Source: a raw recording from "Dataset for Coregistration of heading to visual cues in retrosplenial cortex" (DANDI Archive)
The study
Awake mice are head-fixed under a two-photon microscope inside an air-floated circular chamber with visual cues on its wall. A motor turns the chamber and the mouse walks along with the floor, so its heading relative to the cues changed while its head stayed still. The authors ask how retrosplenial cortex aligns the sense of heading with visual landmarks.

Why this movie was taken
It is one of many recordings of retrosplenial activity during rotation; this excerpt was not chosen for what it shows. One panel shows excitatory cell bodies and neuropil with transgenic GCaMP6s (TITL-GCaMP6s, Slc17a7-Cre; brighter when a neuron fires), excited at 920 nm. The clip has 180 frames over 53.7 s, about 0.3 s apart, each averaging 3 raw frames; pixels are binned 2x2 (2.18 µm; field about 830 µm), lightly smoothed, with fixed contrast. Motion and bleaching are uncorrected; averaging blurs fast changes. Timing uses 10 raw frames/s, though one file field says about 20. The chamber is still at 0.0-3.8 s, then turns at about 19 degrees/s from 3.9 s to the end. Heading starts at 81 degrees and returns there at 22.7 and 41.5 s. Whether lights were on is not recorded. The picture may be rotated or mirrored.

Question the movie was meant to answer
Does the activity of individual retrosplenial neurons vary with the mouse's heading relative to the chamber, and if so, how?

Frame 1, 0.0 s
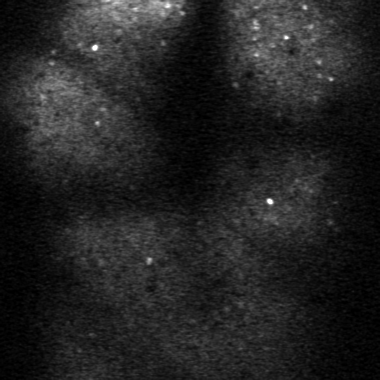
The retrosplenial cortex of this awake mouse is sitting at a constant heading of 81 degrees, and its excitatory population looks mostly quiet, with only a scattering of cells high in calcium. GCaMP6s reports the calcium that enters a neuron when it spikes, rising within a few hundred milliseconds and decaying over a second or more. Bright spots about 10-15 µm across are probably cell bodies, while the diffuse glow between them comes from neuropil, the mesh of dendrites and axons. The broad dark bands dividing the tissue are probably shadows of large surface vessels, perhaps including the midline sinus, so silence there cannot be read as inactivity.

From other work, retrosplenial cortex receives visual input and head-direction signals from the anterior thalamus, and some of its neurons fire preferentially at particular headings. Rotation will sweep the mouse through every heading; because the head itself stays still, vestibular drive should be minimal, leaving cues and walking as likely drivers.

A few cells, such as the isolated one below the dark band in the close-up, far outshine their neighbours. One frame cannot separate firing from steadily high calcium or strong expression. A heading-tuned cell should brighten again each time its heading returns.

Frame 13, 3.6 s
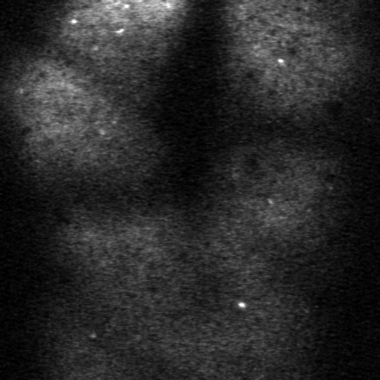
The retrosplenial neurons are changing which cells fire even though heading has stayed at 81 degrees, so something other than heading change is driving this activity. The very bright cell below the dark band fades steadily, losing about three quarters of its signal over 3 s, as expected when GCaMP6s loses calcium after spiking stops or slows. Its glow was therefore probably mostly activity rather than strong expression. The tissue slides by about 2.5 µm over the same seconds, however, so slow refocusing may contribute. Several cells on the upper right also dim together within 1-2 s, perhaps after a shared burst before the movie began.

Meanwhile, a lower cell climbs from about 1 s to a bright plateau by 2.4-3.0 s and holds, which suggests sustained or repeated spiking rather than one brief burst. Others on the upper left and right also switch on and stay bright. Neighbours changing in opposite directions argue against a focus shift as the whole cause. The neuropil brightens by about 15% in most patches during the first 2 s, which suggests a rise in shared input. Spontaneous walking, arousal or recurrent cortical input could be responsible, so a single brightening during rotation will not prove heading tuning.

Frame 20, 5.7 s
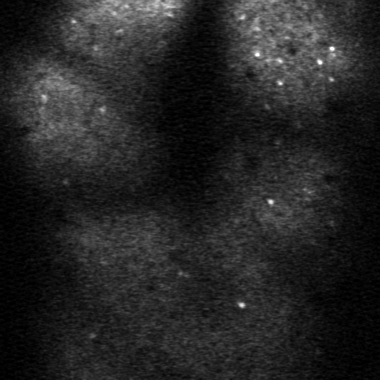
The retrosplenial population reorganises within about a second of the chamber starting to turn. No new cell is clearly on at 4.2 s, but by 4.8 s several excitatory neurons on the upper right have switched on, along with a few elsewhere. Recruitment is staggered: two cells nearer the dark central band are bright by 4.8-5.1 s and then dim, while two farther out reach full brightness at about 5.4 s. The surrounding neuropil also brightens, suggesting shared input to that patch. Meanwhile, bright cells on the upper left fade.

The mouse has turned only about 35 degrees, so the sequence could reflect different preferred headings, but rotation onset, visual motion, walking or arousal could equally drive it. Walking might also shift the focal plane, though the steady lower cell and staggered timing argue against that as the whole cause. Heading-tuned cells should fire again near 23.6 s, when these headings recur without a new onset.

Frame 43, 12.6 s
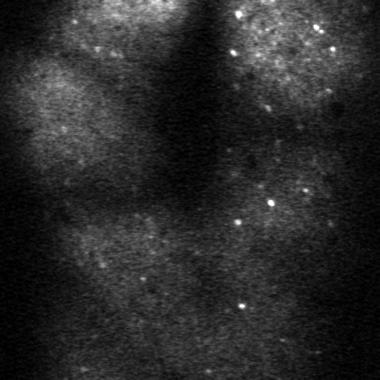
The retrosplenial population lets its first active group go quiet and then recruits a different one while the chamber keeps turning, about 130 degrees over this interval. Most upper-right neurons that lit up after rotation began have dimmed by 6.9-8.1 s, as expected if firing falls and GCaMP6s loses calcium. A few cells brighten by 9.0 s, and near the dark central band two others appear by 11.4 s and climb over about a second, one on each side of a longer rise in an outer cell.

This second wave has no rotation onset to explain it. Preferred headings could, but so could walking or arousal: at 12.3 s the brain jumps by about 4 µm and returns, and by 12.6 s neuropil brightens across the field, most strongly in the upper right. The border cells start to rise before that jump, so refocusing alone does not explain them. Tuned members should return near 30-31 s.

Other neurons follow different rules. The bright lower cell and one at the upper-right edge stay bright throughout, so narrow tuning is unlikely. The strong cell below the dark band fades from about 9.6 s, drops again at the jump and is fully bright one frame later, so loss of focus explains at least its final dip and recovery.

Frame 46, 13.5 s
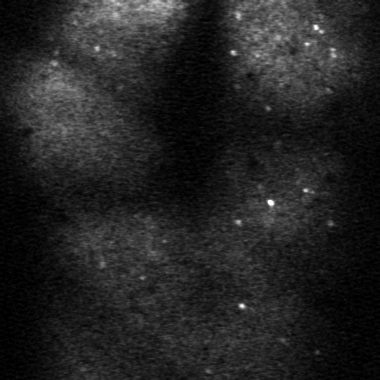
The second active group is already losing calcium, while a few of its upper-right neighbours take over. Both neurons bordering the dark central band dim over 0.9 s, the upper one most sharply, as expected if firing has stopped or slowed. The surrounding neuropil and several faint cells elsewhere dim too, so a shared input or arousal signal may be waning. A slight focus shift could contribute, especially since the upper cell fades quickly for GCaMP6s.

Against that decline, one upper-right neuron switches on by 12.9 s and stays on. Another becomes visible beside a cell near the outer edge as that cell dims, leaving the two about equally bright. Such opposite changes between neighbours suggest separate firing, although focus remains an alternative for the close pair. The mouse has turned only about 17 degrees, so a sequence of preferred headings is possible. If so, the newcomers should return near 31.7 s.

The strong cell below the dark band stays bright, so the decline is not universal.

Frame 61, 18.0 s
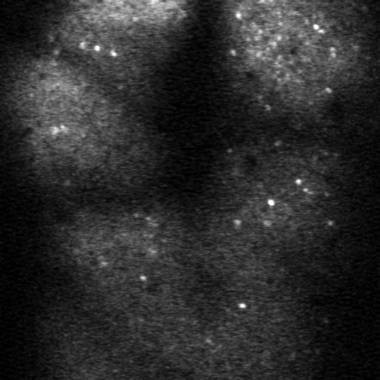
The retrosplenial tissue moves briefly through the focal plane near the end of this 85-degree turn, and a field-wide rise in calcium signal follows. Before that, change is slower: a lower-left neuron brightens by 14.7-15.0 s, as expected if renewed spiking builds up GCaMP6s calcium, and an upper-right cell fades after 15.6 s.

Between 17.1 and 17.7 s the brain slides by about 6 µm. The strong cell below the dark band loses most of its signal and a middle upper-left cell nearly vanishes, while the left pair, barely visible until then, appears one soma at a time, at 17.4 and 17.7 s. By 18.0 s the tissue has moved back and the strong cell is fully bright again. The pair's sudden arrival is therefore at least partly refocusing, but both somata remain visible after the return, so their calcium is probably raised too. If heading drives them, they should return near 36-37 s.

Neuropil brightens by about a fifth in the upper-right and lower tissue between 17.4 and 18.0 s, and elsewhere too, while many faint cells appear. A few micrometres of movement should change diffuse neuropil little, so a shared input linked to walking or arousal is more likely.

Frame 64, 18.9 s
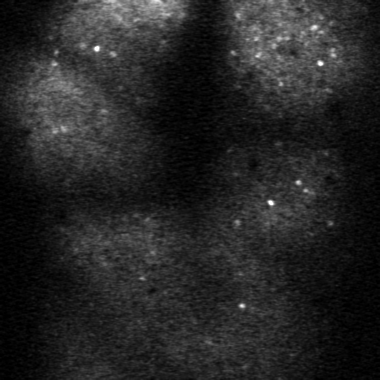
One upper-right retrosplenial neuron most likely fires a strong burst while much of the activity around it fades. It is at background at 18.0 s, faint at 18.3 s, among the brightest cells by 18.6 s and still bright at 18.9 s. A rise within 0.3-0.6 s is fast but possible for GCaMP6s during a burst. Its outer-edge neighbours change little and the strong cell below the dark band nearly holds, so a focus shift alone is unlikely. The same neuron was also among those firing at 5.1-5.4 s, when the mouse faced about 100 degrees away from its present heading, so a single narrow preferred heading already looks unlikely.

Meanwhile the left pair, the upper-right cell bordering the dark central band and many faint cells dim as neuropil fades, consistent with a waning shared input. The lower-left neuron loses about 40% of its signal between 18.3 and 18.6 s, quick but within reach of GCaMP6s decay, so no brain movement is needed. At the upper edge of the left patch, another cell appears by 18.3 s and persists more weakly, perhaps separate firing.

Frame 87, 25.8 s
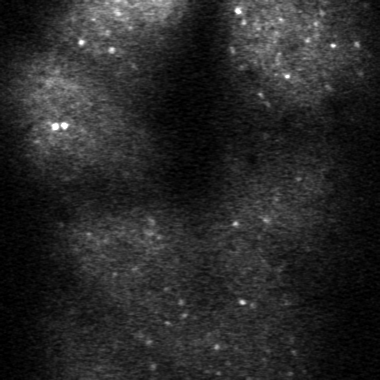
As the mouse turns about 130 degrees past its starting heading, the retrosplenial population does not repeat the response it gave after rotation began. The headings of that first group recur near 23.6-24.3 s, yet most of its upper-right neurons stay dark. By 24.0-24.6 s, after few stood out at 23.4 s, the neurons that light up are those of the second group: one beside the dark central band, another farther out and, more weakly, the upper border cell. They last fired together near 12.6 s, about 130 degrees away, so narrow heading tuning is a poor explanation for either group. The brain slips slightly at 24.3 s and neuropil rises with it, which fits walking or arousal better.

The cell that burst at 18.6 s fades progressively over 2-3 s, matching GCaMP6s decay and supporting real firing. An outer-edge neighbour brightens by 21.3 s and stays on, so its tuning, if any, is broad.

At 25.5-25.8 s the left pair blazes, faint cells appear in the lower tissue, and the strong cell below the dark band, already weak, disappears. Surviving cells shift together by about 9 µm, so brain movement into another depth probably explains much of this turnover. The pair's brightening, far from its earlier heading, therefore cannot yet count against tuning.

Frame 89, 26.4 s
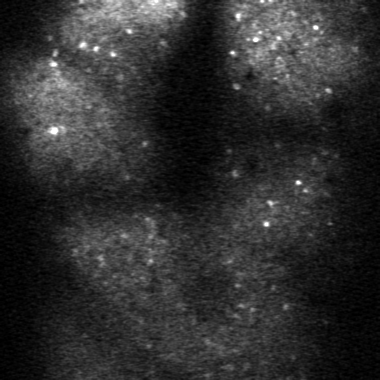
The retrosplenial tissue slides back through the focal plane while calcium signal rises across the whole field, so this 0.6 s turnover mixes refocusing with a real surge in activity. Neuropil brightens by roughly a fifth in every patch, including those where cells are sparse. A return in depth should barely change such diffuse signal, and an input linked to walking or arousal is the likelier cause. Surviving neurons on both sides shift together by roughly 7-8 µm as several in the upper-right, central and lower tissue dim or disappear.

In the left pair, one neuron falls from very bright to weak as its close neighbour stays bright. That is fast for GCaMP6s decay, but expected if the two lie at slightly different depths. By 26.4 s other neurons stand out in the upper left, upper right and below the dark band on the right, several of them absent 0.3 s earlier. Their simultaneous arrival in distant patches fits refocusing, the shared surge or both.

The mouse turns only about 11 degrees, so heading is a poor explanation. Neither the pair's brightening nor this loss can be used to judge tuning.

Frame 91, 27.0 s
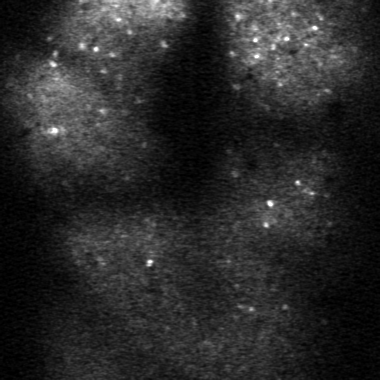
The retrosplenial tissue has largely stopped sliding, with surviving cells now staying within about 3 µm, and the field-wide surge is subsiding. Neuropil in the lower tissue loses more than half of its extra signal by 27.0 s, as expected for GCaMP6s decay once a shared input ends. Some faint cells there dim sharply by 26.7 s, fast enough that settling in depth probably adds to it.

Against that dimming, one lower-left neuron, barely visible at 26.4 s, becomes the brightest cell in its patch by 26.7 s and stays bright. A burst is plausible, but so is its soma entering focus. Below the dark band on the right, one cell brightens while a close neighbour dims, again separate firing or slightly different depths. In the upper right, two cells brighten progressively over both steps, which resembles calcium build-up more than a sudden refocus.

The mouse turns only about 11 degrees. If heading drives these cells, they should return near 45-46 s. The surviving left-pair neuron stays bright, dimming only slightly.

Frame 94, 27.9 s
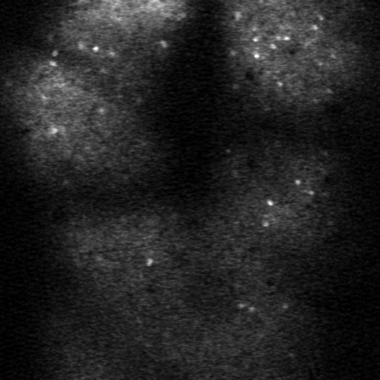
The retrosplenial population is quietening after the movement, with many active neurons losing brightness in small steps over 0.9 s. The surviving left-pair neuron, the lower-left neuron and several cells below the dark band on the right fade progressively, staying within about 2-3 µm of their positions. That fits GCaMP6s decay as spiking slows, and the lower-left neuron's rise and gradual fall make a burst more plausible than before. The neuropil dims too, so a shared input, perhaps arousal from the movement, is waning.

One cell at the lower edge of the upper-right patch peaks at 27.3 s and then loses about a third of its signal by 27.9 s, an ordinary decay after a short burst. A dark spot nearby, probably a vessel, becomes more distinct as the neuropil around it changes, so a slow depth drift may still add to the fading.

Against the decline, an upper-right neuron nearer the dark central band stays bright, so firing probably continues there. With only about 17 degrees turned, these changes say little about tuning.

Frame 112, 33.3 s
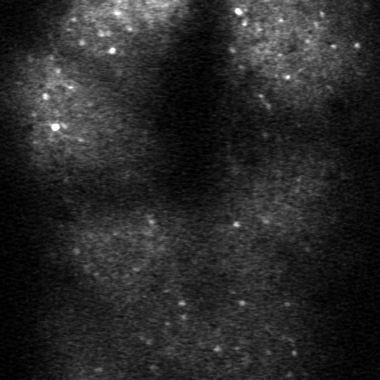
The retrosplenial population first quietens, then the second group fires again, before another brain movement confuses the picture. By 30.6 s most cells have faded; the lower-left neuron sinks to near background by about 29.7 s, and the brightest cell below the dark band on the right declines gradually, consistent with GCaMP6s decay as spiking slows.

By 31.2-31.5 s one neuron in the left patch and several in the upper right, including one bordering the dark central band, switch on and stay bright to 32.7 s, favouring firing over a momentary refocus. They are the same upper-right neurons that fired near 12.6 s, and the timing roughly matches their predicted return. The support for tuning is weak, however, because they also fired together near 24.6 s, about 130 degrees from this heading.

At 33.0-33.3 s that group dims. One soma of the left pair blazes with its partner weaker beside it and thin processes, probably dendrites, nearby, and cells appear throughout the lower tissue. Surviving cells shift together by about 9 µm, and much of the pattern repeats 25.8 s although the mouse faces some 140 degrees away. The pair's brightening again cannot test tuning, although real firing may contribute.

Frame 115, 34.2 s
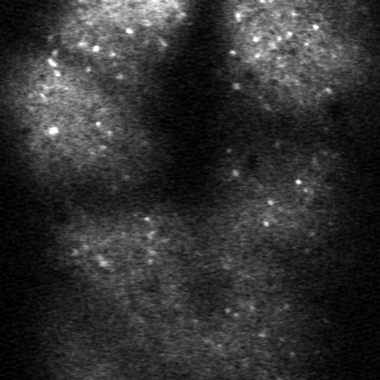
The retrosplenial tissue passes back through the focal plane just as calcium signal surges across the field, so this turnover combines a depth change with real activity. Cells hold nearly still until 33.6 s, but by 33.9 s many on both sides and in the lower tissue fade together, along with the thin processes beside the left pair, too fast and too widely for GCaMP6s decay. By 34.2 s other neurons appear abruptly in the upper left, upper right and below the dark band on the right.

Over the same 0.6 s neuropil brightens by roughly a fifth in every patch, to the highest level so far. Diffuse tissue should be nearly indifferent to a few micrometres of depth, so a shared input linked to walking or arousal is likely.

Both parts resemble 25.8-26.4 s, yet the mouse now faces about 150 degrees away from that heading. Such a recurrence points to movement and what accompanies it, perhaps walking, rather than heading tuning.

The left patch keeps one very bright soma, which moves with the surrounding tissue and is the same cell of the pair throughout; its weaker neighbour is lost. The pair's predicted return at 36-37 s will be harder to judge, since that site is already bright.

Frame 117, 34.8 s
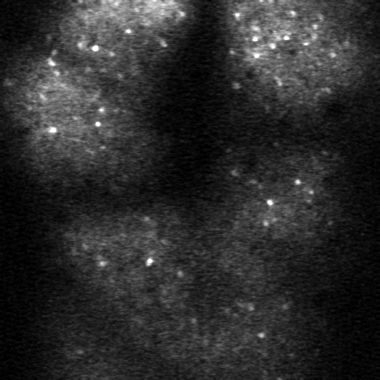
The retrosplenial tissue has almost stopped sliding, with surviving cells moving by only about 2 µm, and the field-wide surge is fading, yet individual neurons are still appearing at different times. In the lower left, one goes from barely visible at 34.2 s to its patch's brightest by 34.5 s and stays on. Another appears in the left patch as its neighbour brightens, and below the dark band on the right one cell brightens while a nearby one dims. Several upper-right cells brighten over both steps, closer to GCaMP6s build-up, while an outer neighbour and much of the lower neuropil dim.

This closely repeats 26.4-27.0 s with the same cells, the lower-left neuron among them, although heading differs by about 150 degrees. Narrow heading tuning cannot explain that recurrence; settling at a similar depth, firing linked to movement and arousal, or both fit better.

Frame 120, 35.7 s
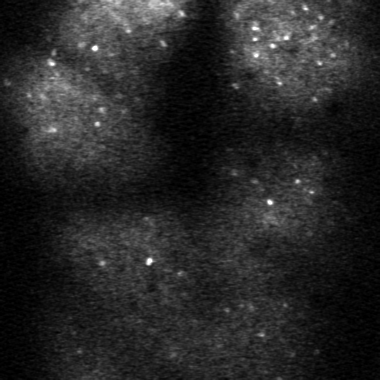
Retrosplenial activity is now diverging between patches, with left-patch neurons quietening while several upper-right neurons probably begin firing. In the left patch, the broad soma at the left-pair site dims in steps over 0.9 s, and two cells nearer the dark central band fade more mildly. With surviving cells staying within about 2 µm, this fits GCaMP6s decay as spiking slows, though slow depth drift could contribute, since a cell below the dark band on the right also disappears.

In the upper right, one lower-edge neuron is brighter by 35.1 s and persists, another starts faintly at 35.4 s, and two more stand out only at 35.7 s, while others there dim. Staggered starts favour separate firing, but the latest need another frame.

The lower-left neuron stays bright, unlike its fading after the earlier movement, so its activity does not simply repeat with the movement. The mouse turns about 17 degrees; these headings recur only around 54.5 s, after the movie ends.

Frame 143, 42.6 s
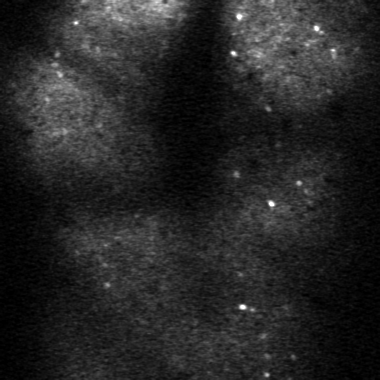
The retrosplenial population quietens over about 3 s, then recruits different neurons as the mouse turns about 130 degrees past its starting heading. Many upper-right cells fade progressively by 39.0 s, fitting GCaMP6s decay, and the lower-left neuron follows after a plateau about 2 s longer than after the earlier movement, so its firing is not a fixed copy of that episode.

Against this decline, the lower-right neuron that was bright early in the movie climbs again between 36.9 and 39.0 s and stays bright while the tissue is still, probably through sustained firing; any tuning is broad. An upper-left neuron switches on by 38.1-39.0 s, and two outer upper-right cells brighten between 39.6 and 41.4 s. The left pair shows no return at 36.9 s, one soma only continuing to fade, which counts against heading tuning unless it lies out of focus.

The brain moves by about 5 µm at 41.7-42.0 s, neuropil rises modestly, and by 42.3-42.6 s the two neurons bordering the dark central band are bright. These belong to the second group, not the first, and they previously fired around headings about 145 degrees away. Their timing therefore gives no support for heading tuning and instead follows the movement.

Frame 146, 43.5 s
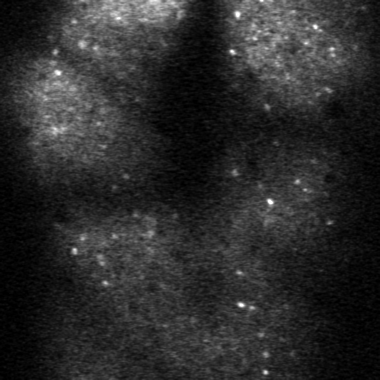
The retrosplenial tissue is moving through the focal plane again, while calcium signal begins another rise across the field, so only part of this turnover is new firing. The strong cell below the dark band loses more than half of its signal by 43.2 s and is bright again by 43.5 s, too brief a dip for GCaMP6s decay, while surviving cells shift together by about 5 µm and partly return. The left pair sharpens into two somata at 43.2 s, then blurs and dims as different cells appear in the lower left. This pair has now brightened during all four of the larger brain movements from 17.4 s on, at very different headings, which argues against heading as its main cause.

The two neurons bordering the dark central band stay bright at first and then start to dim, so their calcium is probably high. They are the same cells that lit near 12.6, 24.6 and 31.5 s, at headings spread over more than 100 degrees, so narrow tuning to this heading is unlikely.

By 43.5 s neuropil brightens by about 10-20% in all patches and many small spots stand out, consistent with arousal-related input, with sharper focus adding to the spots.

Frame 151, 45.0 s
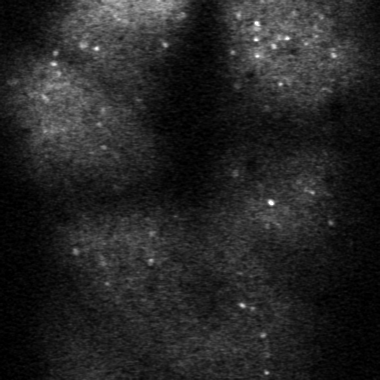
The retrosplenial tissue is settling after its latest movement as a field-wide calcium surge peaks and fades, again with different neurons appearing in turn. Neuropil in every patch reaches its maximum at 43.8 s and has lost most of the excess by 45.0 s, consistent with a brief shared input. Several left-patch cells become visible by 43.8 s; one at its upper edge then persists as its neighbour fades. A lower-left neuron appears at 44.1 s and dims by 45.0 s. Surviving cells shift by only about 2-3 µm, so abrupt, widespread arrivals probably combine a small depth change with real firing.

This is the same lower-left neuron as before, and it has now appeared about 0.9 s after each of three movements, despite different headings. That favours a movement-linked depth change or arousal over heading; it is also over 1 s ahead of its predicted 45.5 s return.

In the upper right, cells appear in a stagger from 43.8 to 44.7 s and most stay on, so some are probably firing. Both neurons bordering the dark central band dim progressively over about a second, as expected from GCaMP6s decay after a burst, while the cells around them rise.

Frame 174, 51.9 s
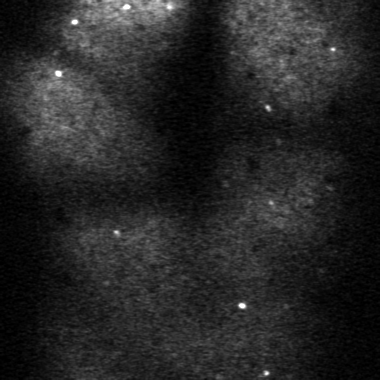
The retrosplenial population quietens as the mouse turns about 130 degrees, then a sparser set of neurons takes over, this time without obvious brain movement. Most upper-right and lower-left cells fade progressively between 46.2 and 50.7 s, and the strong cell below the dark band follows, fitting GCaMP6s decay as spiking slows. Surviving cells and dark vessel spots stay almost in place, making separate firing a better explanation than in recent intervals.

One outer upper-right neuron shows a clear transient: visible at 46.2 s, brightest at 47.1-47.4 s, down to about a third by 50.7 s and nearly gone by 51.9 s, as expected from a burst. It is the neuron that burst at 18.6 s and fired at 5.1-5.4 s, and the mouse now faces almost opposite to its heading at 18.6 s, so a single preferred heading does not describe it. Others hold on: one at the edge of the left patch from 45.9 s, one in the upper left from 48.9 s, while a lower-right cell grows brighter, suggesting sustained spiking. Several more stand out only at 51.9 s.

The second group was due near 49-51 s, yet the upper-right patch is then quiet, with no bright pair beside the dark central band. This weakens the case for heading tuning in that group, unless those cells lie out of focus.

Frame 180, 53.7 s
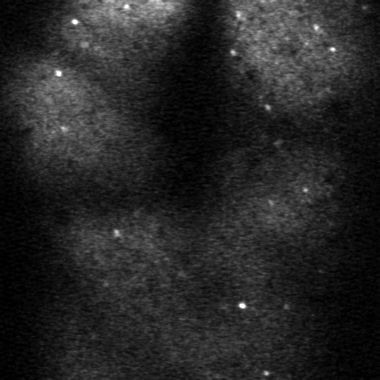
Several upper-right retrosplenial neurons are probably starting to fire again after the quiet spell, as the mouse turns about 34 degrees. One bordering the dark central band is faint at 52.8 s and bright by 53.4 s; a second along that border and one farther out emerge from about 53.1 s and remain at 53.7 s, as expected if spiking builds up GCaMP6s calcium. Nearby neuropil brightens by 53.4-53.7 s, suggesting shared input. Surviving cells shift about 5 µm at 53.4 s and then return, so refocusing may add to this, but recruitment begins earlier. Below the dark band a cell switches on at 52.2 s, while an upper-left neuron fades by 53.1 s.

These are the same border cells that lit near 12.6, 24.6, 31.5 and 42.6 s. Their headings then fell in two groups about 130-145 degrees apart, and the present one lies about 60 degrees from the nearer group. Each of these firings came close to a movement of the brain, so walking, arousal or movement fits better than narrow tuning. The movie therefore shows heading tuning for none of these groups convincingly, though without correction for depth it cannot exclude it.

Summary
Excitatory retrosplenial neurons receive visual, head-direction and movement-related inputs, and GCaMP6s reports their spiking as calcium that rises quickly and decays over roughly a second. Only scattered cells are bright at any moment. Their identity was already changing at 0-3.6 s, before rotation, and further upper-right neurons lit from about 4.5-4.8 s, soon after it began. A different upper-right group, including two cells bordering the dark central band, fired near 12.6, 24.6, 31.5, 42.6 and 53.4 s.

The brain shifted by about 4-9 µm at 12.3, 17.4-17.7, 25.5-25.8, 33.0-33.6, 41.7-43.2 and 53.4 s. Neuropil brightened across the field within about 0.3-0.9 s of most shifts, by roughly 12-40% in the four largest events (peaks at 18.0, 26.4, 34.2 and 43.8 s), and then lost half of that in about 0.5-1 s. This timing resembles GCaMP6s decay: published half-decay in transgenic mice is about 0.4-0.65 s (PMC4177405). The surges are therefore probably real, shared activity rather than only refocusing. The lower-left neuron at 18.0 s lies about 40 µm from the one seen after later movements and is a different cell.

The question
The movie gives no evidence that activity varies with heading. Heading tuning predicts the same cells at the same heading. After alignment, patterns of cells one turn apart (about 18.8 s) are uncorrelated (median trace correlation about -0.06), whereas simulated tuned cells with GCaMP6s-like decay would give about 0.8-0.9. The group that fired after rotation began was absent when its headings recurred near 23.9 and 42.7 s (pattern correlations 0.08 and 0.19). In contrast, patterns at 27.0 and 34.8 s, about 1 s after a movement and 149 degrees apart, correlate at 0.85, and those at 25.8 and 33.3 s, 143 degrees apart, at 0.87.

Time since the last brain movement therefore orders this population better than heading does. With fewer than three turns, constant speed, one direction and uncorrected depth, weak or broad tuning cannot be excluded.

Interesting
1. A three-step sequence recurs with movement: border cells light up, other cells appear while the brain is displaced (25.8, 33.3 s), then a third set dominates as it settles (27.0, 34.8, 44.4 s). I am confident of the recurrence. Depth certainly contributes, since the strong cell below the dark band dips and recovers within a frame or two of several shifts, but it does not account for the neuropil. Register frames to a z-stack, or add an activity-independent red marker.

2. The field-wide surges look like movement or arousal input to retrosplenial cortex. A second recording from this mouse shows the same link between brain shifts and later brightening at least as strongly, and a third shows it weakly; one other mouse showed no delayed rise. Confidence is moderate. Align traces to walking speed and pupil size, including while the chamber is still.

3. One outer upper-right neuron burst at 5.1-5.4, 18.6 and 47.1 s, and more weakly near 35.7 s, at headings of about 105, 3, -170 and -32 degrees. The last strong burst came while the tissue was stable. It clearly fires, but not for one heading; cue position, speed of walking or internal state could drive it. More turns, in both directions and in darkness, with behaviour recorded, would separate these.

